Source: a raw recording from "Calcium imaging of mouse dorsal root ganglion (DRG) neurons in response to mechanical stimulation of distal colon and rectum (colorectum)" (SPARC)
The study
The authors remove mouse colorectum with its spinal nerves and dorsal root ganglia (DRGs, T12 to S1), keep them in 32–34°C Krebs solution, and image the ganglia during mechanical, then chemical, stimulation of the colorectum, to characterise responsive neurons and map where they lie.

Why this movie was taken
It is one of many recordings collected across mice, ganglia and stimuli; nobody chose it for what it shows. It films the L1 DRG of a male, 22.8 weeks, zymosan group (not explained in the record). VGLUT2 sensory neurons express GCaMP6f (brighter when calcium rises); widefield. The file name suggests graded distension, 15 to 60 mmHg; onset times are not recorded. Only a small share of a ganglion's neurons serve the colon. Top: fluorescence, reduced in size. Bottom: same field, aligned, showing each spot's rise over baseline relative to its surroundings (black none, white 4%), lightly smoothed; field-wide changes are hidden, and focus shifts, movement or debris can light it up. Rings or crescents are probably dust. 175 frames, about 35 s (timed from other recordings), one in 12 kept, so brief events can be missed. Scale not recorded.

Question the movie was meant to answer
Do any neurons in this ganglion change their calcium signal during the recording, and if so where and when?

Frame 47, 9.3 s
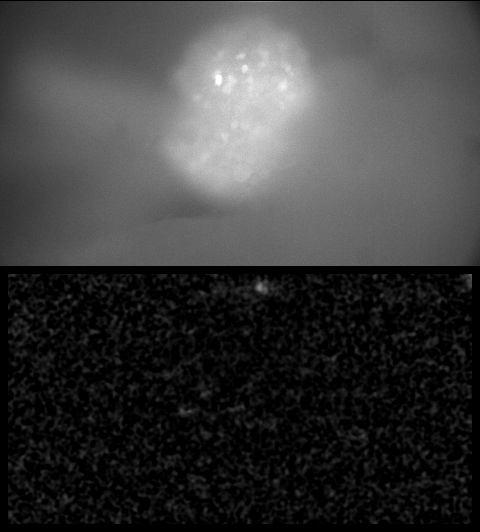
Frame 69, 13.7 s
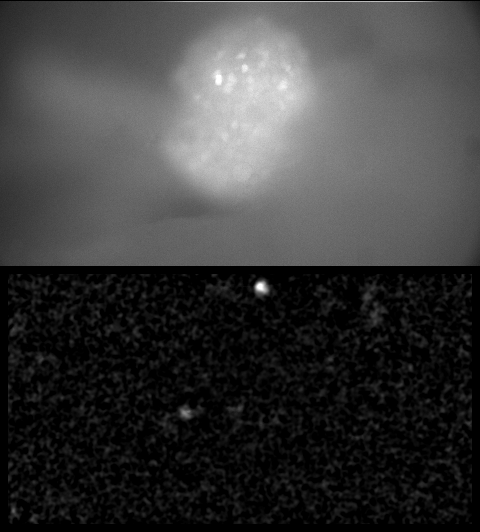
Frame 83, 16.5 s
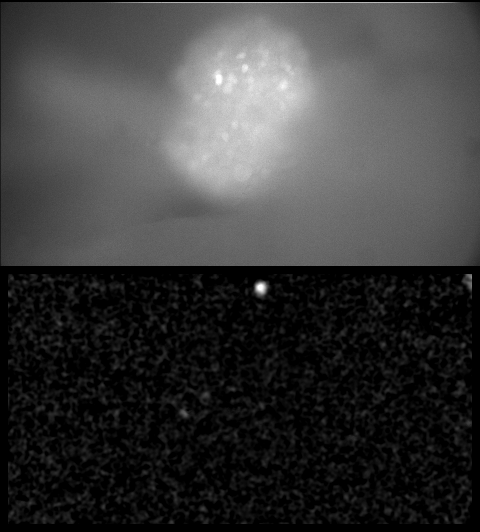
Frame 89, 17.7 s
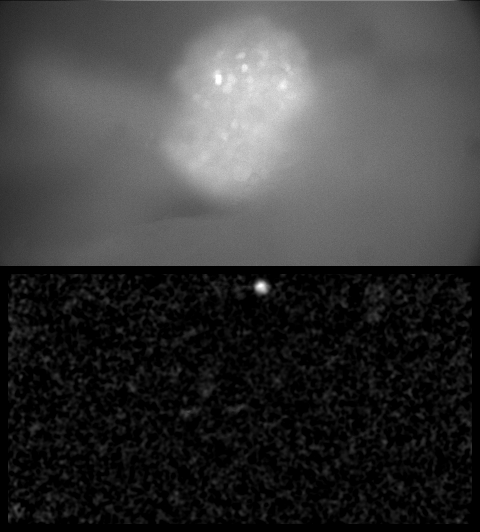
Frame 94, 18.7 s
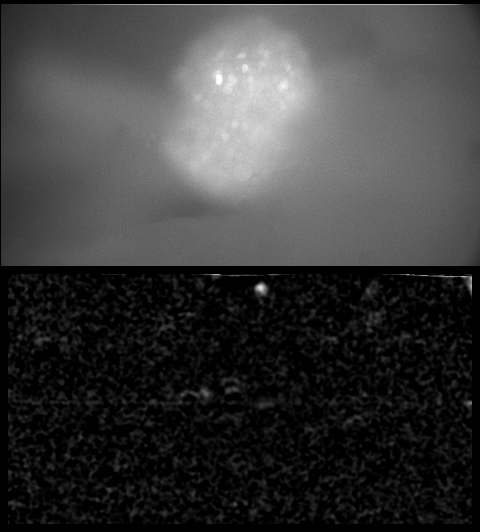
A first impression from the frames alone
Four progressively larger displacements may be a built-in record of the graded distension. Seen: displacements at about 7.8 to 10.3, 12.5 to 17.1, 18.7 to 23.3 and 25.1 to 29.8 s grow in size and end 6 to 7 s apart. According to the earlier notes they recur at the same times in another distension recording of this ganglion. Four graded steps would match the 15 to 60 mmHg in the file name. Inference: the first step looks short because movement appeared only late in it. If every step lasts about 5 s, its true onset would be near 5 s, just after the edge soma stopped. That would recover the missing onset times and allow stimulus-locked analysis across the dataset.

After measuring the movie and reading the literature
Ganglion shifts record the colon-inflation steps
In this one ganglion, filmed twice, the image shifts four times by growing amounts that fit four growing inflation steps of the attached colon; ganglia from three other mice showed the timing clearly in one, roughly in one and not in one, and the growth in none.

No pressure log exists for this recording, so the cause is inferred. What is seen is that the ganglion image shifts four times, by growing amounts, in both distension recordings of one ganglion. In three other mice the growth does not appear (0 of 3), and the timing appears clearly in one, partly in one and not in one.

Inflating the colon should pull on the nerves that leave it, and through them on the ganglion. The deposited stack had already been aligned: the ganglion stays put while a black strip at the top grows and shrinks. In the second recording strip and dust move together, so strip width plus the leftover ganglion movement gives the true displacement. Here it averages 0.60, 1.18, 5.14 and 10.55 reduced pixels, against a baseline scatter of 0.037. Steps 3 and 4 last 4.9 and 5.0 s.

The reader was right that the first step looked short. The 7.8 s start is only when the alignment began to correct; movement begins at about 5.4 s as a slow ramp. The edge soma rises from about 2.8 s and peaks at 4.6 s, before that step, so the step does not explain its rise.

A fair rerun of the timing test is modest for this movie (p 0.046) and similar or stronger for Lyr2_1d (0.026), L2 (0.004) and L6 (0.027); shear (0.80) and 20200130 L1 (0.99) show nothing. Against a general clock: L2's steps are not steadily graded and its later edges run up to about 0.7 s early; L6 fits only 1.5-2 s late, lacks a third on-edge and reverses direction at the fourth; 20200130 L1 moves clearly only at the last step. Part of the delays could be clock error, since movie times are borrowed. This meets the reader's refutation test in part, so the hope of re-timing the whole dataset is not supported.

The two recordings of this ganglion might be one trial on two cameras. Different cells fire and jitter is unrelated, so separate trials are likelier, but this is not excluded.

Sampling one frame in 12 and aligning the stack blur small shifts and edge times, and alignment made the false 7.8 s start; they could not create 5-s shifts of 10 pixels.

The nearest paper, PMC7991386, makes this ordinary: 5-s steps of 15, 30, 45 and 60 mmHg, movement up to 50 microns at 60 mmHg and, by caption, a plot of shift through a distension protocol. I did not find in print the shift being used to date the stimulus. That is a convenience for re-users, and says nothing new about sensory neurons.

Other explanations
1. Registration artefact alone: 0.02. Against: dust moves with the border in Lyr2_1d; L2 has no moving border and its ganglion itself steps. Registration did create the apparent 7.8 s start.
2. Spontaneous colon contraction or chamber drift: 0.04. Against: roughly 5-s steps at the same times in two recordings, similar timing in another mouse. Drift is also present (creep within steps; 1.45 px left at the end).
3. Main and Lyr2_1d are one trial seen by two cameras, so the repeat is not independent: 0.05. The microscope does record two planes at once. Against: a soma rising 10.5% in main shows at most 0.8% in Lyr2_1d, and two rising 13% and 8% there show under 2% in main; baseline jitter r -0.30 and -0.19; fast background brightness r -0.20. Focal depth and separate camera noise weaken these tests; slow drift r 0.72 is compatible with bleaching in either case.
4. Focus change rather than lateral shift: 0.01. Shifts reach 10 px; sharpness changes a few percent at large steps in Lyr2_1d, so some focus change accompanies them.

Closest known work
Nearest, PMC7991386 (opened): same lab, preparation, stimulus and motion; plots the shift during a distension protocol and treats it as an artefact to remove. Left as new: only reading the shift backwards to date the stimulus, in this ganglion.
PMC6513768 (opened, selected passages): same 5-s pressure steps and computer-controlled valves; says DRG movement must be kept to a few microns. Differs: lumbosacral DRG; no displacement record in those passages.
PMC6305597, PMC9142688, PMC5559509 (search results only, a check, not opened): motion correction in calcium imaging; abstracts' openings mention no dating of a stimulus.

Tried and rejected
Dust tracking in main above 3 px: locked on to stationary tissue, border used instead. First comb test had a floor that hid low scores. Second gave the shuffles a coarser grid than the data and only 60 shuffles, favouring the claim; rerun fairly in a check, where main weakened from p 0.033 to 0.046. Conversion to microns rejected because the scale does not fit the file. Folder other3 (present but not opened by me; looks like Lyr2_2s-S) gave no comb (p 0.998) and is not counted.
Data reduction: one frame in 12 limits edge times to about 0.2 s and can hide faster movement; reduction and the authors' registration quantise small shifts. None of these would make four 5-s shifts of up to 10 px. Movie clocks come from other recordings, so offsets between mice (L2, L6) may be clock error.

